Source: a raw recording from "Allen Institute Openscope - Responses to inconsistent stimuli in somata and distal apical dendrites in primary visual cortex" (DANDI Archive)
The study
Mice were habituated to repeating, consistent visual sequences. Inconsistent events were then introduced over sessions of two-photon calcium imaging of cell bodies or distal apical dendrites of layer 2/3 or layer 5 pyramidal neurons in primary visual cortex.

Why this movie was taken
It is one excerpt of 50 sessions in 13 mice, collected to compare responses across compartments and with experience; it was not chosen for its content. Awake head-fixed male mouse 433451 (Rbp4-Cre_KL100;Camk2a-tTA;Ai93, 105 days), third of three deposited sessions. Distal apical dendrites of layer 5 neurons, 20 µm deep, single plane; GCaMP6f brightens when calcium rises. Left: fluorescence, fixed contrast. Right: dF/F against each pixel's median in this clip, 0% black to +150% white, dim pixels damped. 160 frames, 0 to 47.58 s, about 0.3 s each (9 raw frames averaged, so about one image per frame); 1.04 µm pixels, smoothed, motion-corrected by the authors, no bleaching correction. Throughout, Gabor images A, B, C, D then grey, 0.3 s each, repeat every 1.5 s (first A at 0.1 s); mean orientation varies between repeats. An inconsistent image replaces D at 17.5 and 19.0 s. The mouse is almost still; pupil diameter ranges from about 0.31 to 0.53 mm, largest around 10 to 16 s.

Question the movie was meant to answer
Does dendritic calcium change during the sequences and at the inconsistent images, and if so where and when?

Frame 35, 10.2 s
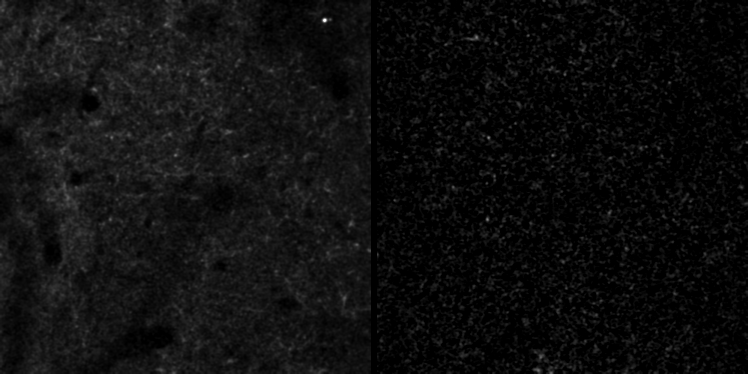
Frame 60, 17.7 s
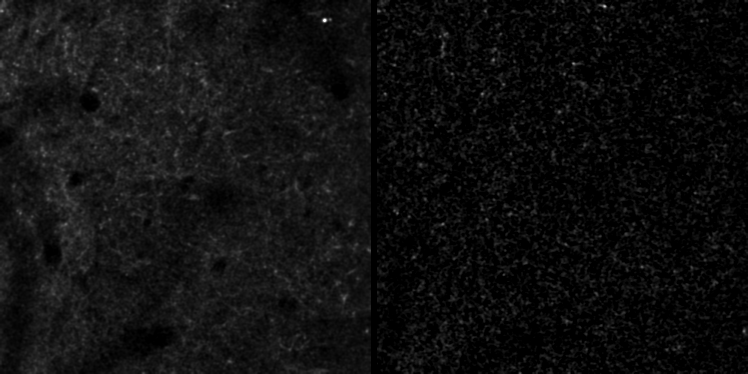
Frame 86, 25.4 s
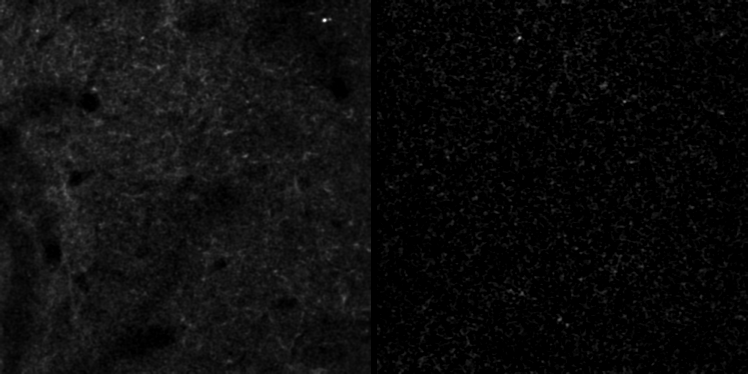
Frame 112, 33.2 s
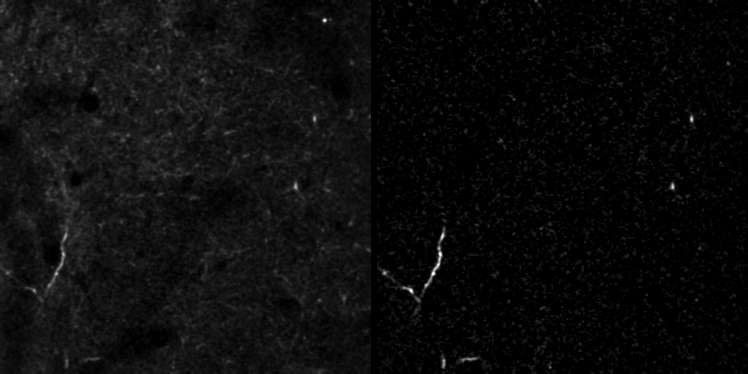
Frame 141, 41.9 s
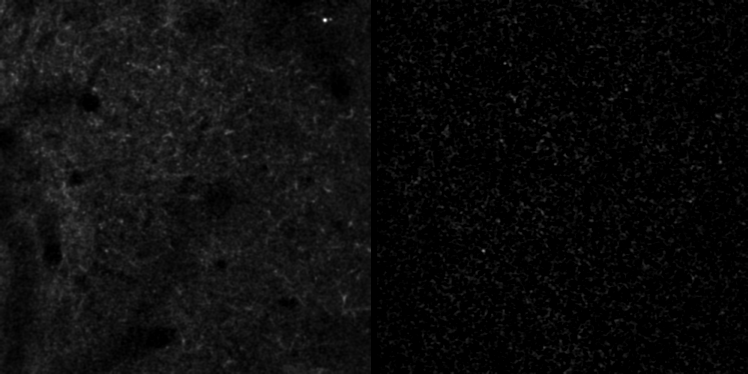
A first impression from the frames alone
A distributed three-part set of processes recurs together, with slow decay and no fixed place in the sequence. Seen in frames: at 16.2 s the oblique lower branch, the beaded thread above it and a single compact spot far across the field are active together. At 35.3 s all three are active again in the same places, with the smooth long branch. At 36.5 s faint remnants of all three remain although the smooth branch is silent. At 39.2 s the spot and a piece near the oblique branch reappear. The onsets fall in different parts of the cycle: the notes put the first rise in B at 15.6 s, and the second event appears at C. Both events outlast ordinary transients (15.6 to 17.4 s in the notes, and 35.3 to 36.5 s here). Inference: they may be parts of one neuron's tuft, or a tuft with an axon, driven by internal or state-related input rather than by D. The notes describe these processes separately and do not link them. Two clear events are few, and the 36.5 s frame may be the tail of the second.

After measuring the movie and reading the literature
Scattered dendrite pieces flash together, likely one neuron
Three dendrite pieces, the farthest two about 240 µm apart in mouse visual cortex, brightened together in five of six bursts of one of them in 48 seconds, as expected if they are cross-sections of one neuron's dendritic tree, though this was not traced.

What cannot be settled here comes first: no z-stack, no traced connection and no full-session traces were available, so whether these pieces belong to one cell is inferred.

The imaging plane, 20 µm below the brain surface, cuts the branching tops of layer 5 neurons into scattered pieces. The first reader noticed three that lit up together twice: an oblique branch, a beaded thread, and a spot about 210 µm from the branch.

The recurrence is real. The branch had six peaks in 48 s. The thread joined all six; the spot joined five and missed the smallest, at 22.7 s. With masks drawn only from the 16.2 s event and that event excluded, thread and spot followed the branch at 0.83 to 0.91; the spot ranked above all other distant active spots, whose median was near zero. In quiet frames the coupling fell to 0.44 to 0.69 but exceeded shuffled data. Motion and repeated frames do not explain it, and the rises are in the raw panel. Averaging over 0.3 s can hide short lags, so 'together' means within a frame or two.

Some measurements count against a strict unit. The spot peaks late in one event, one part leads by two frames in two of five, and the thread has three small peaks with little branch signal. Most other structures active at 16.2 s are not members.

Two parts of the description weaken. Decay is slow in some events only. Timing in the sequence is undecided: first rises cluster near image B, steepest rises do not. Internal drive is untested; the pupil relation may be chance (p 0.08).

Distant correlated pairs also occur in both other sessions of this mouse. Other mice had too few active spots to judge. This set was silent in the other sessions.

The simplest explanation is one neuron's tuft with tuft-wide calcium events, about 75% for all three parts. That is established biology: branches of single layer 5 neurons in awake V1 correlate at 0.92 (PMC6974354), and Rbp4-Cre tufts are known to cross a plane in separate places (PMC11677229). The source paper set its segmentation to allow discontinuous pieces in one region. Nothing new is established.

One loose end: two spots far from the branch were bright in two large events but nearly absent at 11.7 s, when the branch was almost as bright. If they are the same tuft, a large event skipped part of it. A second neuron is more likely.

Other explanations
1) Two or more neurons with shared drive (about 20%). For: the exceptions above; other processes join only some events (198,62 and 222,92 are bright at 16.2 s, silent at 35.3 s). Against: correlation survives removing the field mean and beats other distant active spots; quiet-frame coupling 0.44-0.69.
2) Coincidence in field-wide bursts (under 2%). For: 11.7 s and, less, 16.2 s are busy times. Against: five events with mask from one; 49 far pairs against a null maximum of 1.
3) Motion, focus, projection or averaging (under 2%). It is a single plane with no projection, so the pieces are not superimposed from different depths beyond the optical thickness. Averaging 9 raw frames (0.3 s) cannot create recurrence of separate places, but can hide lags below 0.3 s and make different cells look simultaneous. The 48 s excerpt sets the small count. dF/F scaling is not the source: rises are in the raw left panel.
4) Part is an axon (about 5%, overlaps the others). A beaded look does not decide it.
5) Visual drive by image B or by the orientation of a repeat (compatible with one tuft). For: first rises near B. Against: about 32 repeats gave six events, and the other onset measure is unclustered. Orientations were not supplied, so untested.

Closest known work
Nearest, PMC6974354 (Francioni 2019; opened as passages): layer 5 neurons of awake mouse V1; branches of one tuft correlate at r = 0.92 (25 fields, 14 neurons), still or running, dark or gratings; under 3% of transients branch-specific, mostly the smallest. Same: area, cell type, widespread tuft events; even the one small event missing from the spot would fit. Differs: sparse labelling with reconstructed cells; here dense label, identity inferred. Left as new: nothing established.
PMC11677229 (opened): Rbp4-Cre layer 5 tufts in barrel cortex grouped by temporal correlation; many components are branches crossing the plane at different places; warns of wrong merging, checked with SCAPE volumes. Differs: area, task.
PMC10192216 (opened) and PMC10860604 (opened): the source papers, see above.
PMC8979587 (not opened; abstract only): back-propagating spikes fail to evoke calcium in some layer 2/3 branches; related to the novel case, different cell type.

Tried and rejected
First traces used right-panel masks at a wrong offset (374, not 377 px) and gave r 0.01-0.54 between parts; a check measured the offset, a check replaced them. A template of all distant pixels active in event 1 recurs only weakly with the branch (r 0.35, p 0.007), and of 14 far spots strongly active in event 1 only 43% had r>0.3 elsewhere: most of what lights with the set at 16.2 s is not part of it. Wider membership: 179,180 follows in the large events (whole-clip r about 0.7) but not in quiet frames (r 0.14, p 0.12), and 353,61 misses the 4-unit level at 9.6 s; both stay probable only. Phase locking and pupil link not established. Same set on other days silent.

